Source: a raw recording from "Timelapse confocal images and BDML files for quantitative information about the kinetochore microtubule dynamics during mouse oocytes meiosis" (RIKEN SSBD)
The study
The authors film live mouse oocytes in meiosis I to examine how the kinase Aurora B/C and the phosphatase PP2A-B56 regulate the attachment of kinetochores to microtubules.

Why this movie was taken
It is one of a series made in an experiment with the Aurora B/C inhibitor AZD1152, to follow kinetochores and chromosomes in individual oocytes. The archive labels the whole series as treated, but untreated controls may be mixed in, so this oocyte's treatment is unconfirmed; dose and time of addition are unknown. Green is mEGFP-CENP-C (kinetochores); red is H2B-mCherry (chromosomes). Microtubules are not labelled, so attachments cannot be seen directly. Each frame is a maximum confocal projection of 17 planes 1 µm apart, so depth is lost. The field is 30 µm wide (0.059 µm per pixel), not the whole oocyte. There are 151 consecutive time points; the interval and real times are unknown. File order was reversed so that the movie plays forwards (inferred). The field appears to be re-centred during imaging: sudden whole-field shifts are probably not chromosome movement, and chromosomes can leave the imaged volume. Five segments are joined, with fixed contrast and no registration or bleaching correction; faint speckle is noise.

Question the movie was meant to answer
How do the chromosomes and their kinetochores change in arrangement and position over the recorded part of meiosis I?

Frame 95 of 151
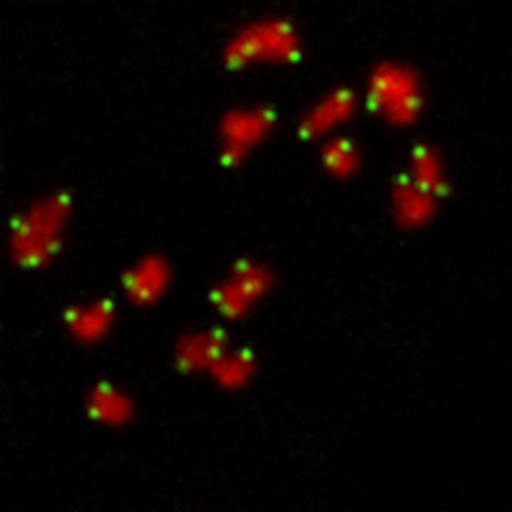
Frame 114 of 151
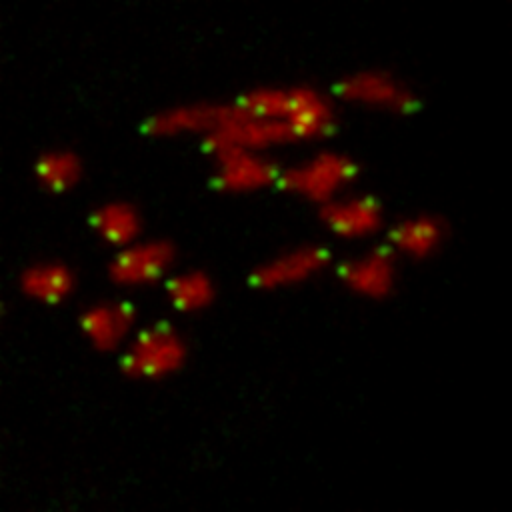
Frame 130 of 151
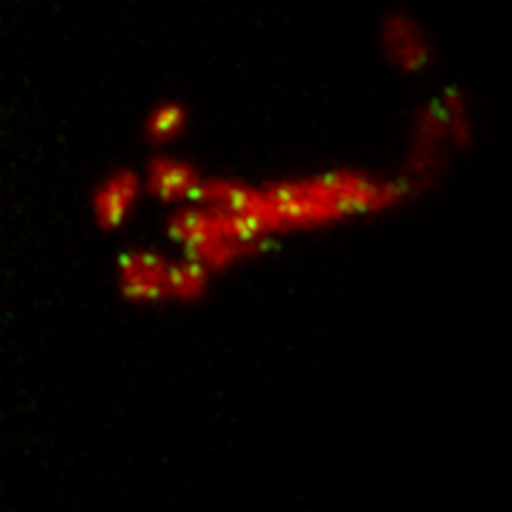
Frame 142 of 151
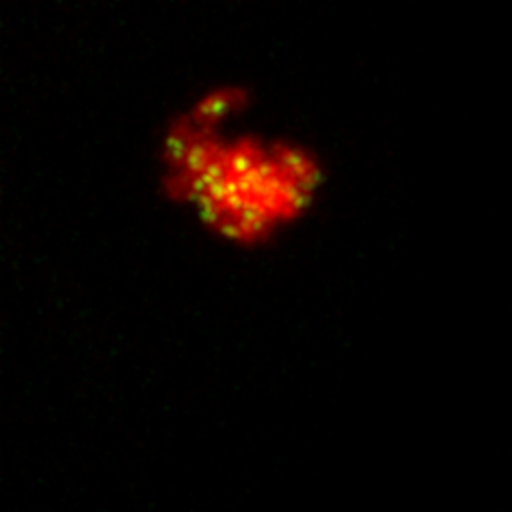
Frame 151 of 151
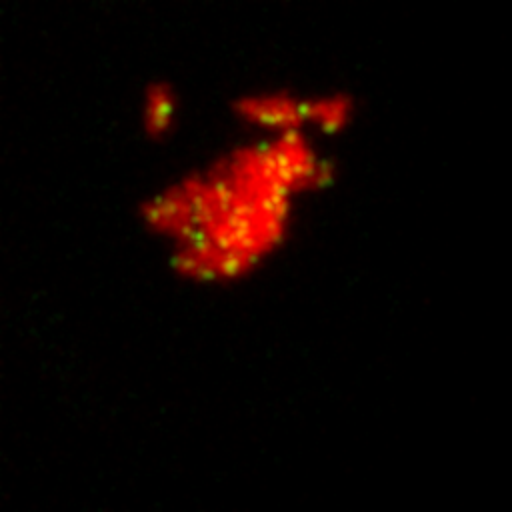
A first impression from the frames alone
Abrupt parallel extension of the bivalents, then recoil into one mass without two daughter sets. Seen: over about two frames (123–125) the chromosomes become a long bundle of parallel, still continuous H2B with CENP-C foci along it, then shorten to one compact mass by about frame 140. No two matching sets appear. Established: homologues are released at anaphase I onset, and disrupted Aurora B/C can give failed cytokinesis. Inference: this could be anaphase-like spindle elongation with homologues still linked, followed by spring-back. The main alternative is a spindle tipping end-on (before 123), into the plane, and end-on again, which the dimming and recovery of H2B support. A third is late congression of overstretched bivalents.

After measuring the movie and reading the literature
Failed egg division: chromosomes stretch, then regroup
In one mouse egg cell out of four filmed, the chromosomes formed a long bundle and then drew back into a single clump with no two sets seen, which may be a first division that started and failed, although the cause and even the start of separation were not tested.

The tests that would prove failed anaphase (tubulin, cell outline, a securin or separase readout, 3D tracking) could not be run on this projected, two-label movie. What follows is one event in one of four oocytes.

Late in the movie the chromosomes lie in one long bundle and then draw together into a single clump. That is there: the group spans about 26 um at frame 125, 17.5 um at 135 and 9 um at 140, with no gap in H2B along the bundle. No two sets are seen in the field through frame 151. All three sibling oocytes form two sets from about frame 147-149.

The reader's 'abrupt extension of the bivalents' is probably mostly tilt. The group was already 22-30 um long at 100-116, then narrowed along one axis only while H2B and foci vanished and returned with the length. The single bivalent that could be followed reached 5.9 um, less than the 6.7-7.0 um of stretched bivalents earlier, though it did lengthen by about 28% over two frames, and strands inside the bundle could not be resolved.

Tilt may add to the later shortening too, since H2B dips again at 139-142. But there the mass also shrinks across its axis, and it is still only 11.5 um long at 151 when the signal is back. That net regrouping is unlikely to come from the projection.

CENP-C foci change from mostly round (4-18% elongated) to about a third elongated at 125-127 and about half from 131. Siblings do the same at visible anaphase clearly in two of three; the third is inconsistent. Two siblings reach 28-29% before anaphase, so only the rise from about 130 is firm, and crowding in a max projection could make part of it. If real, it resembles the sister-kinetochore change that is reported to need separase (PMC8629431, abstract only).

My best reading, at 58%, is an anaphase-I-like exit with failed segregation. Late congression and tilt remain alive. Homologues still linked, spring-back, a retracted polar body and Aurora B/C inhibition are untested; two published results point the other way.

The outcome itself is of a known kind: oocytes lacking Aurora B/C function misalign chromosomes, start to extrude a polar body and retract it (PMC3937256), and excess cohesion also fails the division (PMC13192740). The source paper was not found and may report this. The first check is already recorded in the original 17-plane stacks: kinetochore pair distances and axis tilt over frames 116-151.

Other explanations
1. Late congression of overstretched bivalents, still metaphase I (about 18%). For: no two sets, parallel alignment, no securin or cyclin B evidence; higher tension or crowding could elongate foci. Against: siblings' metaphase plates keep mostly round foci; the final mass shows no ordered pairs.
2. Spindle tilt alone (about 14%). For: explains 118-125; H2B dips again to 2.1M at 139-142 as the mass becomes smallest, like the dip at 120-123, so tilt may add to the late shortening too. Against: perpendicular extent also falls after 134, unlike 118-123; when the signal returns at 151 the mass is 11.5 um, not 26.
3. Segregation with one set out of field or depth (about 8%). For: 17 um depth; chromatin touches the frame edge at 125-126 and 131-133; dim far end; in L3 only one set is in field at 151, and L8's second set dims within about 3 frames. Against: L3 and L8 show two sets for several frames first, this oocyte never does; the far end rejoins the mass at 134-138; foci 40-51 at 146-151.
4. Display or acquisition artefact, motion blur, splice (about 2%). Against: shape change persists in slow frames; frames run continuously; background noise steady.

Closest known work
Nearest opened: PMC3937256 (passages). Dominant-negative AURKC oocytes have misaligned univalents, begin to extrude polar bodies, fail cytokinesis and retract them; it says this matches high ZM447439 or AZD1152. Same: failed exit with misaligned chromosomes. Differs: univalents rather than bivalents; most AURKC-perturbed (LA) oocytes arrest at metaphase I; no kinetochore-resolved bundle and regrouping in the passages read. Left as new: only the frame-by-frame chromosome course in one oocyte of unknown treatment.
PMC13192740 (preprint, passages): juvenile oocytes, excess cohesion, anaphase I lagging and polar-body retraction in 16.6%. Same: failed first division. Differs: cause.
PMC4534787 and PMC4542505 (reviews, passages): same Aurora phenotype; the second also cites failed APC/C activation and unresolved chiasmata, which would favour no anaphase.
PMC3816256 (passages): Sgol2/MCAK loss overstretches bivalents; AZD1152 reduced that stretch.
PMC8629431 (abstract only): separase and kinetochore conversion. 
PMC8280194 (passages): mistimed securin loss makes oocytes often fail to divide.
PMC12017502: searched, no match.

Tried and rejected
Spacing of nearest foci: close pairs rise from 0.15-0.2 to 0.7-0.8, but crowding alone would do it. Focus shape replaced it, yet its smoothing also merges neighbouring foci of different chromosomes, so it is not free of the same fault; no crowding-matched control was run. Foci counts stay near 40 and cannot count 80 sisters. H2B halving on the isolated object: none seen, so no evidence of separation; its two-focus distance (1.5 um at 113, 0.6-0.8 at 117-122, 0.5-0.9 later) is ambiguous between homologues and sisters. H2B sums come from a max projection with saturated pixels late on, so they are not a conserved quantity. First tracking script failed, corrected in a check. Pair lengths at 114 (first), 113 (first) and 124 snapped to wrong foci and were ignored; 112's 9.3 um pair may join two bivalents.

